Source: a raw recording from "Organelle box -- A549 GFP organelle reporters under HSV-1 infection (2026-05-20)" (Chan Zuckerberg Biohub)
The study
Live human lung adenocarcinoma cells (A549), each well carrying one GFP-tagged organelle marker, were left uninfected or given mCherry-tagged herpes simplex virus 1 (HSV-1) at MOI 3 and imaged by spinning-disk confocal every 3 h.

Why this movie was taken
It is one of 16 infected fields with this marker, in a collection comparing organelles with and without infection; 9 uninfected fields (well D3) are the control. Nobody chose it for what it shows. Four panels of one field: top left, GFP-COG8 (Golgi apparatus), maximum projection that may not span the full cell depth; top right, label-free phase, one plane; bottom left, viral mCherry, which fills infected cells, one plane; bottom right, Hoechst (DNA), one plane. 0.349 µm per pixel. Eight frames at 0, 3, 6, 9, 12, 15, 18 and 21 h after virus addition; cells can move, divide or detach unseen between frames. Contrast is fixed, fluorescence is shown with gamma 0.7, and the brightest parts can saturate. Bleaching, drift and focus are uncorrected. Fields of one well may overlap and are not independent replicates.

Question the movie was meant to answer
Do the COG8 signal, cell shape, viral mCherry and nuclear DNA stain change over 21 h after virus addition, and if so, when and in which cells?

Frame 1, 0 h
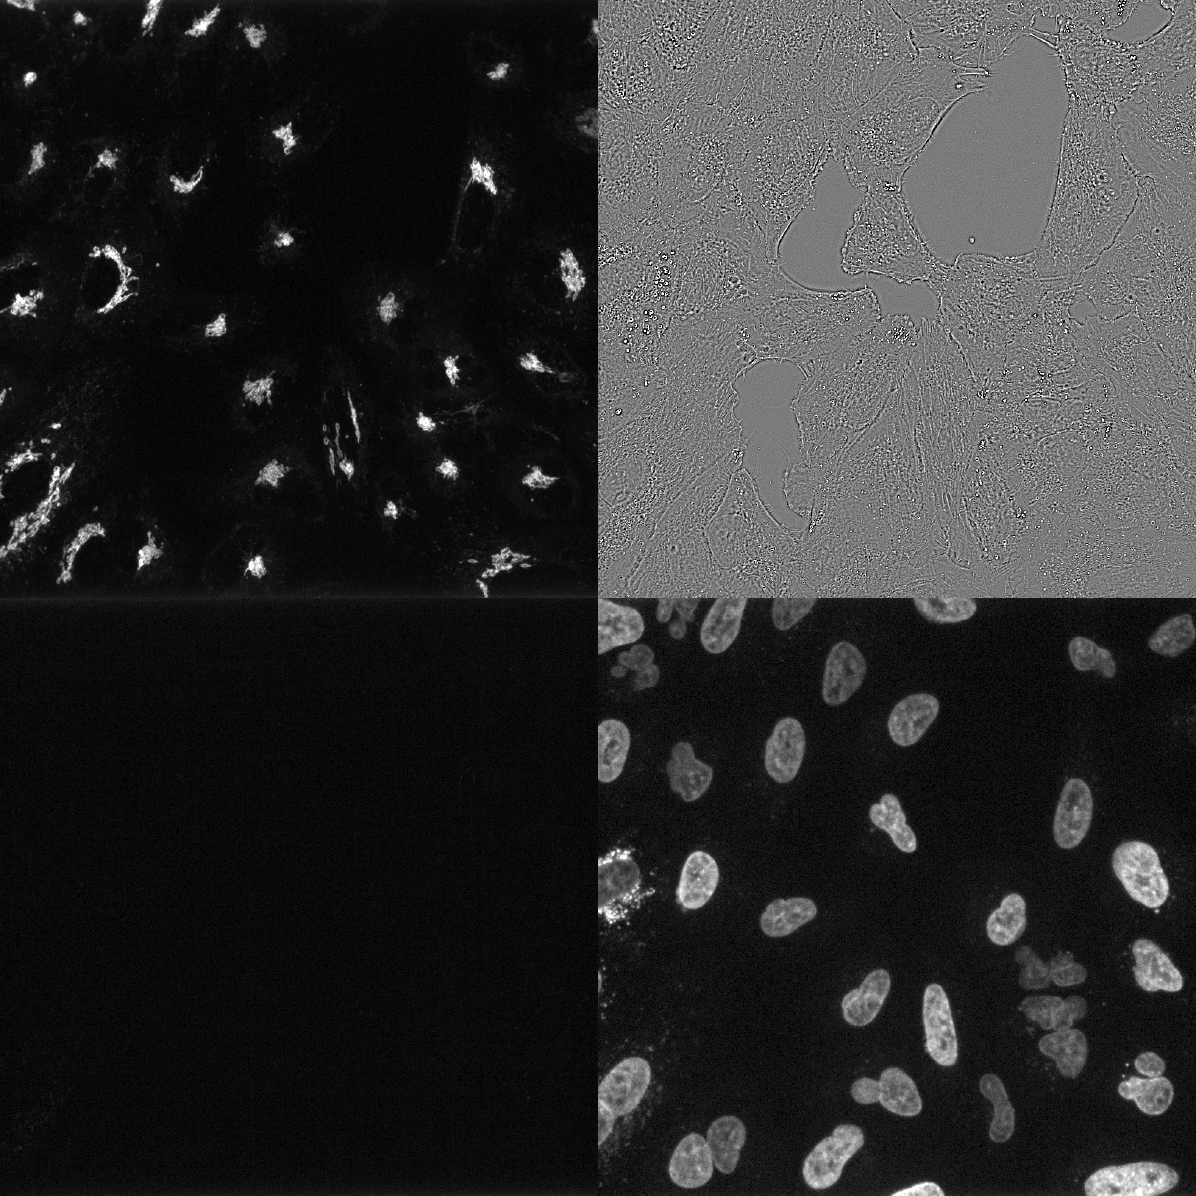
These A549 cells are a flat epithelial sheet in which GFP-COG8 reports the Golgi. COG8 is a subunit of the COG complex, which tethers vesicles recycling enzymes between Golgi cisternae. Microtubules and dynein normally gather the stacks into a ribbon beside the nucleus. HSV-1 should test this arrangement: from other work, its genome replicates in the nucleus, viral compartments displace host chromatin, glycoproteins pass through the Golgi, and capsids acquire their final envelope from trans-Golgi or endosomal membranes. The Golgi often disperses late in infection.

At 0 h the cells show no sign of viral gene expression, as mCherry is at background; this cannot tell us which cells have already taken up virus. Most Golgi are compact juxtanuclear clusters, although a few cells, mainly toward one side of the field, have longer ribbons curving around the nucleus. The cells are well spread and adherent, with cell-free gaps bordered by smooth edges. Many nuclei are oval with textured chromatin, but several are already lobed or fragmented into clusters, probably from earlier faulty divisions, so irregular nuclei alone cannot later be credited to virus. One cell has bright Hoechst granules around its nucleus, possibly dye trapped in lysosomes or DNA-containing debris.

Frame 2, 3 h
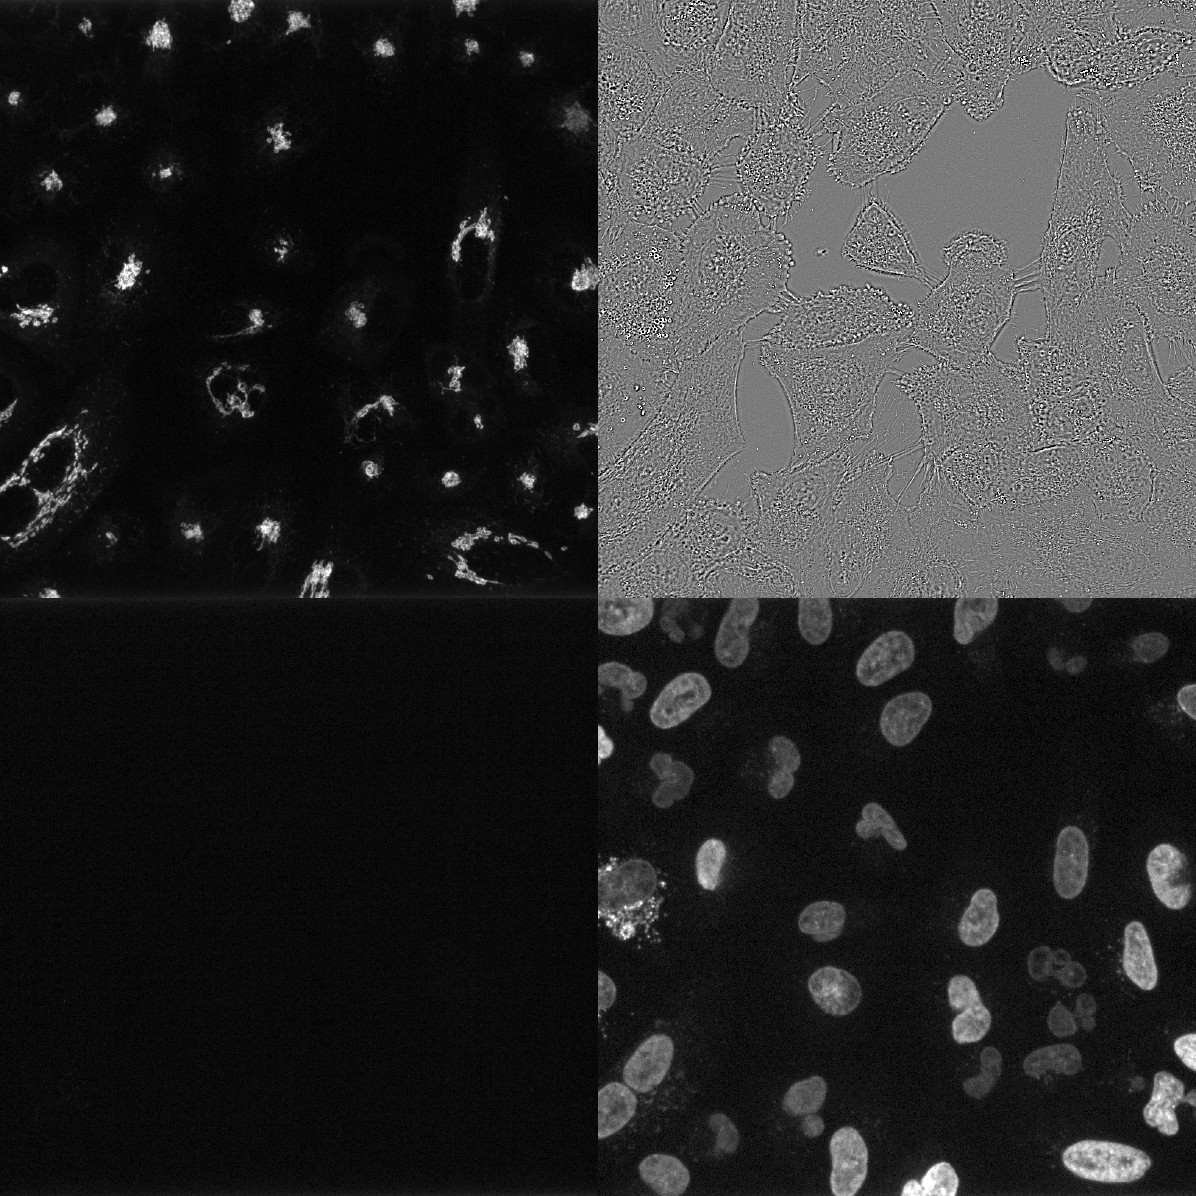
The cells are loosening from one another while viral mCherry remains at background. Around the gaps, several have drawn in their margins, which are now beaded or ruffled, and thin retraction fibres mark where they still hold on to neighbours. A small triangular cell is left almost isolated in the largest gap, though the sheet still covers about nine-tenths of the field. Actomyosin contraction and adhesion turnover probably drive this. Two uninfected fields narrowed their gaps over the same 3 h, so ordinary migration is an unlikely cause; virus entry, immediate-early activity or the disturbance of adding inoculum remain possible. Missing mCherry does not exclude early infection, since the reporter must be made, mature and accumulate.

Most Golgi stay compact, so there is no general dispersal. In a mid-field cell, COG8-marked strands form an open ring around a rounded nucleus with a bright chromatin centre; early virus effects or mitotic entry are possible. The curved ribbons are being remodelled in both directions: a lower right-hand cell's encloses more of its nucleus, while a left-hand cell's long arc has drawn into a compact cluster. Several nuclei are dimmer, but bleaching or a focal shift could explain that.

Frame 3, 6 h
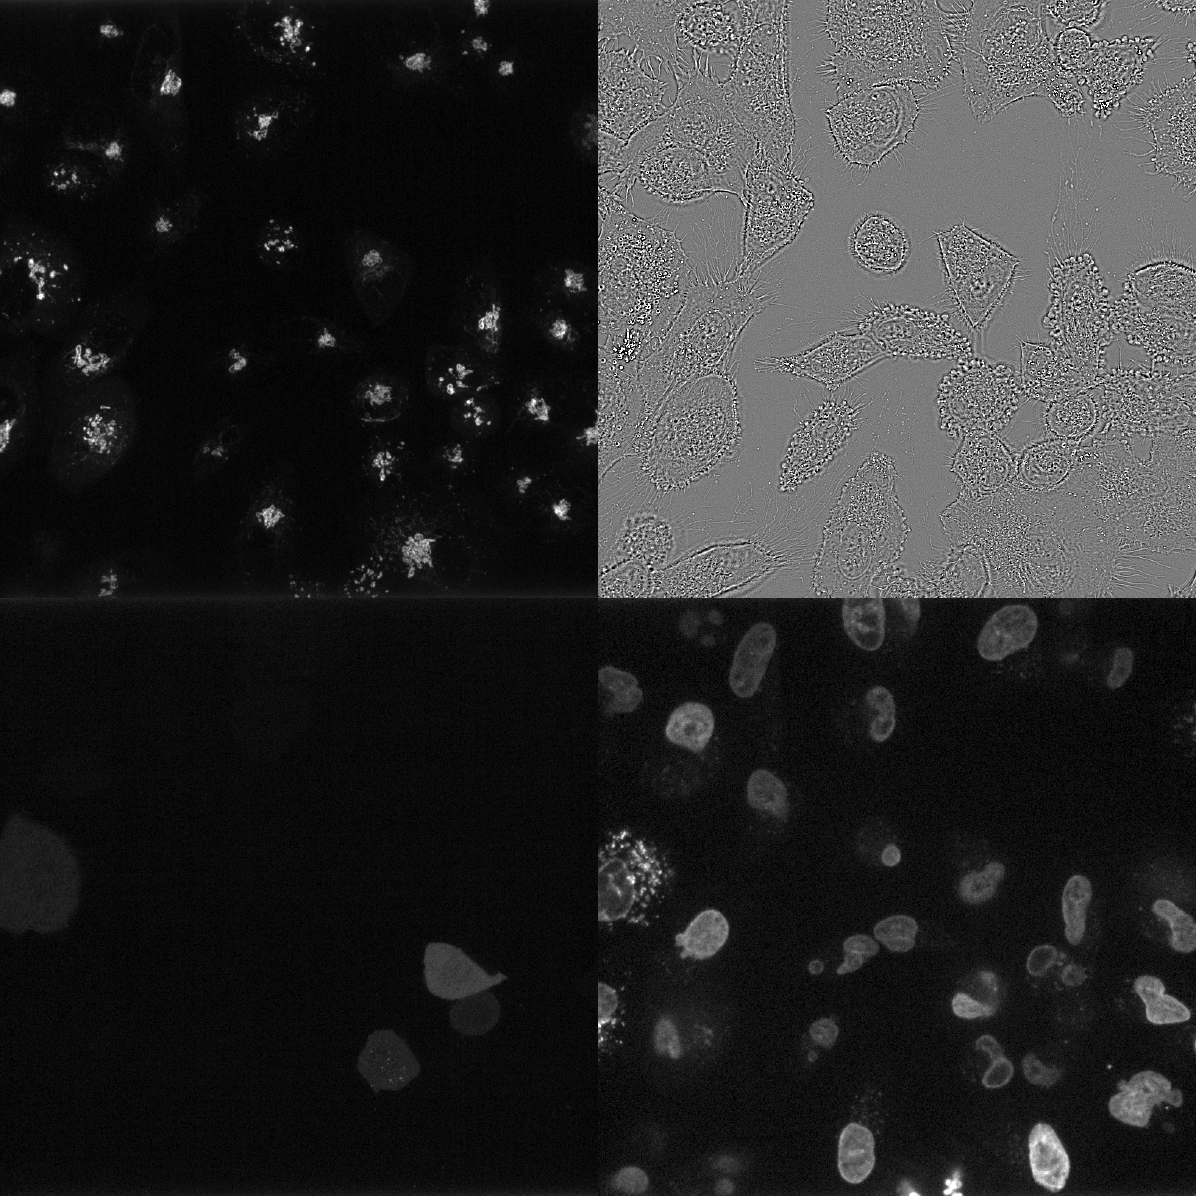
Viral gene expression is now detectable in a minority of cells: mCherry clearly fills four, a large one at the field edge holding the Hoechst granules and three neighbours in a cluster, and is barely above background in two or three upper cells. In three of the four, COG8 is split into scattered clumps, and some of their nuclear lobes stain mainly at the rim. That would fit virus compartments pushing chromatin outward, but fragmented nuclei with faint rims were already in this cluster at 3 h.

Contraction is far more widespread than mCherry: most cells have shrunk, gaps have merged so that cells cover only about three-quarters of the field, and margins carry retraction fibres and rows of small round blebs, a sign of strong actomyosin tension. What is probably the isolated triangular cell has rounded up, its Golgi now separate puncta, yet it lacks mCherry. Such cells are probably infected but below reporter detection, although detachment or stress could also disperse stacks. The long perinuclear ribbons are gone, while many Golgi remain compact. The smaller nuclear profiles may partly reflect rounding out of the single plane. No mitotic figure appears, so mitosis at 3 h stays unsupported.

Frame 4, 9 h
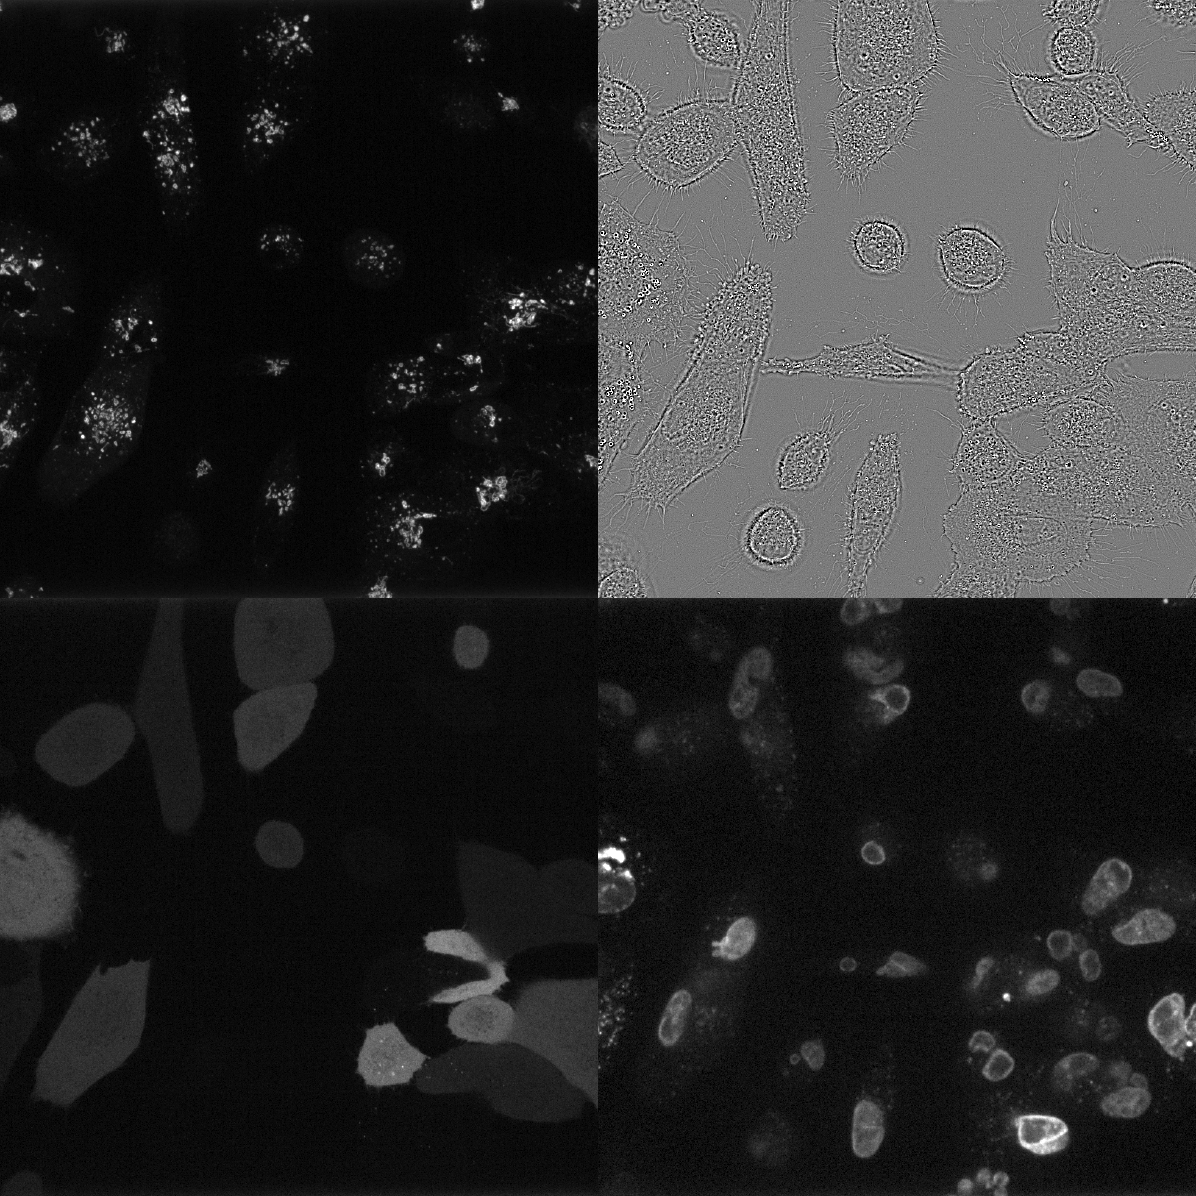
Viral gene expression has spread to well over half of the cells, while brighter reporter in most of those already positive shows continued protein synthesis. The isolated round cell now carries mCherry, supporting the earlier view that rounding and COG8 dispersal can precede detectable reporter. Its polygonal neighbour repeats that order: it has rounded and its COG8 has scattered, with mCherry barely above background.

Golgi dispersal now accompanies mCherry in most of the upper and left-hand cells, whereas several dim or negative cells keep compact clusters. Altered trafficking or microtubule anchoring could be responsible. More nuclei have stained rims and darker interiors, fitting chromatin displacement by replication compartments. The most strongly rimmed, however, is in a lower cell with little or no mCherry, so the reporter probably lags, or that cell is stressed.

Contraction still deepens across the field, with cover falling from about three-quarters to under two-thirds, but it is locally reversible: the right-hand cells have respread into smooth-edged sheets. At upper left, one tall profile with uniform mCherry and two COG8 masses occupies the place of two cells that had separate compact Golgi at 6 h; fusion is possible, as is migration or overlap. Elsewhere sharp mCherry steps argue against cytoplasmic mixing.

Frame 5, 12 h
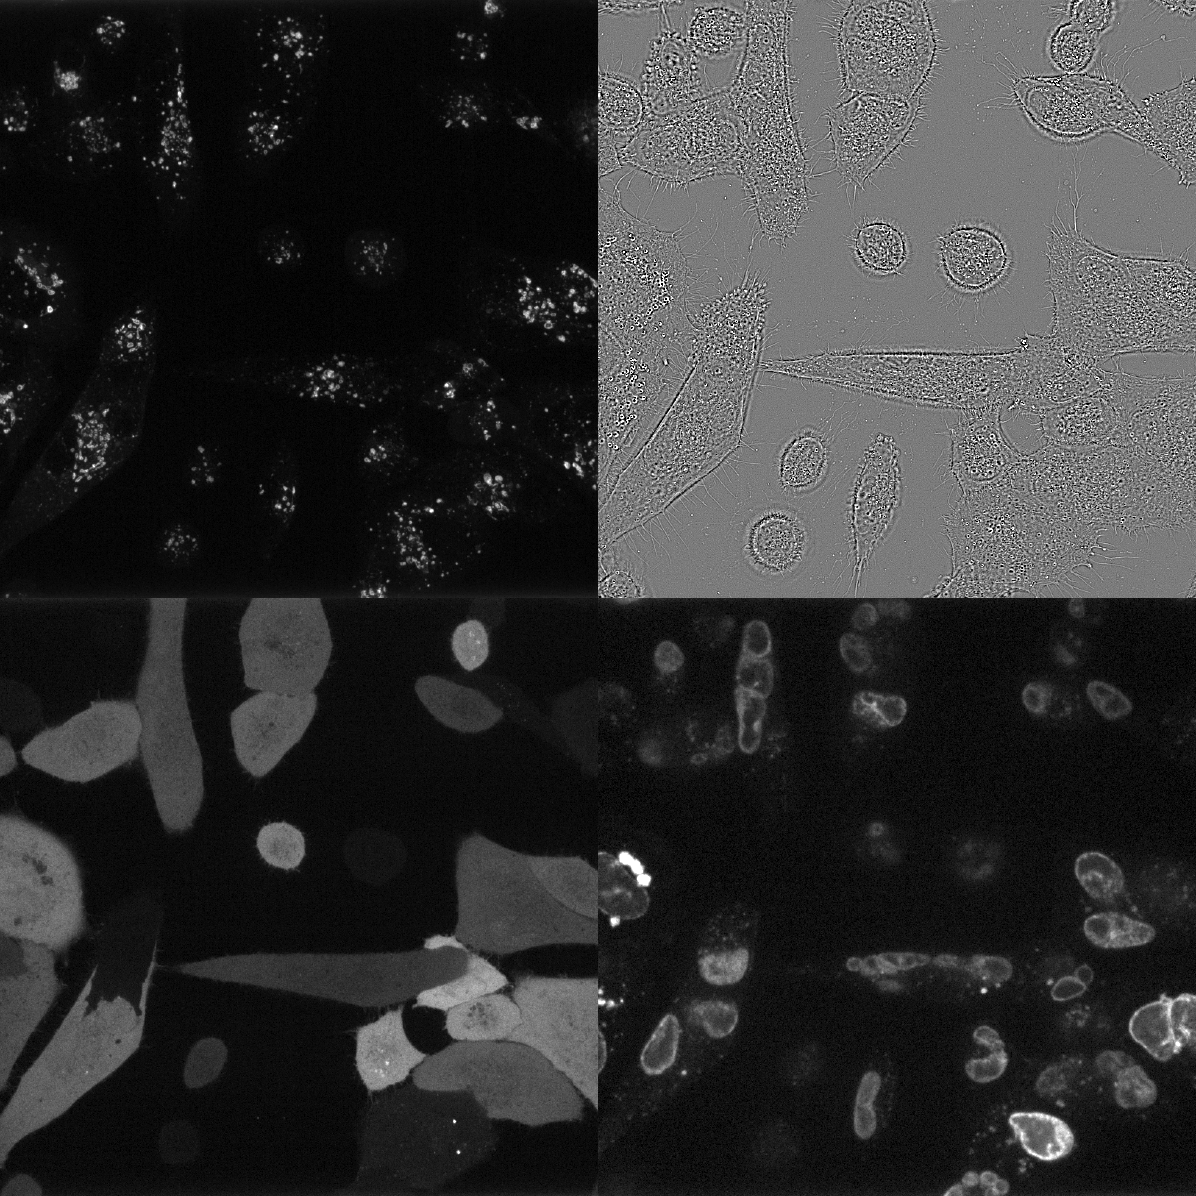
Viral gene expression has reached nearly every cell: mCherry rises in most cells already positive and appears in late starters, including the central spindle and the small oval cell below it. The lower cell with the most strongly rimmed nucleus is now weakly positive, favouring reporter lag over stress alone. The larger round cell remains barely positive, so onset or expression rate still differs widely.

Golgi dispersal has caught up with this spread. Compact COG8 clusters in the oval cell and much of the right-hand sheet have broken into puncta, even where mCherry is weak. More nuclei have rims and dark interiors, consistent with continued chromatin displacement.

The spindle and its right-hand neighbour now form one long profile with uniform mCherry, a row of nuclear lobes and COG8 clumps between their former Golgi positions. Glycoprotein-driven fusion is plausible, but overlap or migration remains possible. The jagged mCherry border in the left-hand pair persists, so those cytoplasms have not mixed.

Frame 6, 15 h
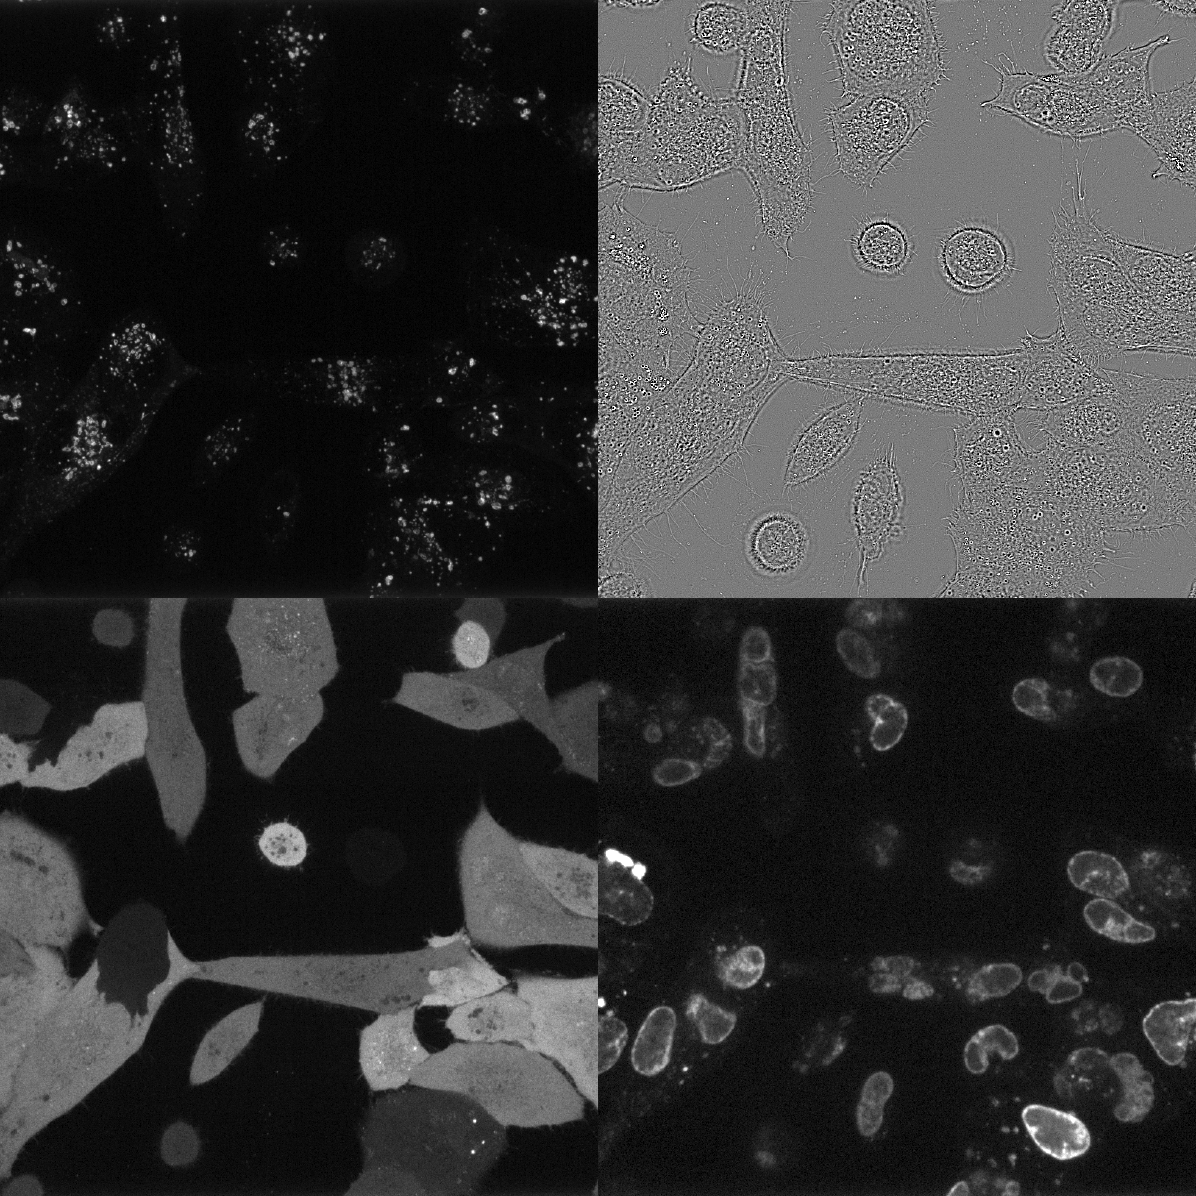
Viral gene expression keeps building in late starters: mCherry rises in the lower round cell, the weakly positive lower sheet cell and the elongated cell at upper right, and becomes clear in a round cell at upper left. The larger round cell remains barely positive and the small peanut-nucleus cell negative, though the latter's COG8 has faded to sparse puncta; stress, reporter lag or focus could explain this. An upper-left cell that kept a compact Golgi at 12 h now has it in coarse clumps with mCherry barely above background, so break-up again starts before strong reporter.

Infection does not lock cells into rounding: the small oval cell respreads into a spindle as its mCherry rises, yet its COG8 stays scattered. Golgi dispersal therefore persists without contraction, probably through altered trafficking or microtubule organisation. Strongly positive cells gain mCherry-excluding spots, already present in a few at 12 h and now distinct in the small round one, possibly swollen vacuoles or endosomes.

The lower-left cells have lost their visible boundary and mCherry step, making fusion plausible, although matching expression could look similar. Sharp borders still separate the dim left-hand cell and the bright cell at the long spindle's end, arguing against general syncytium formation.

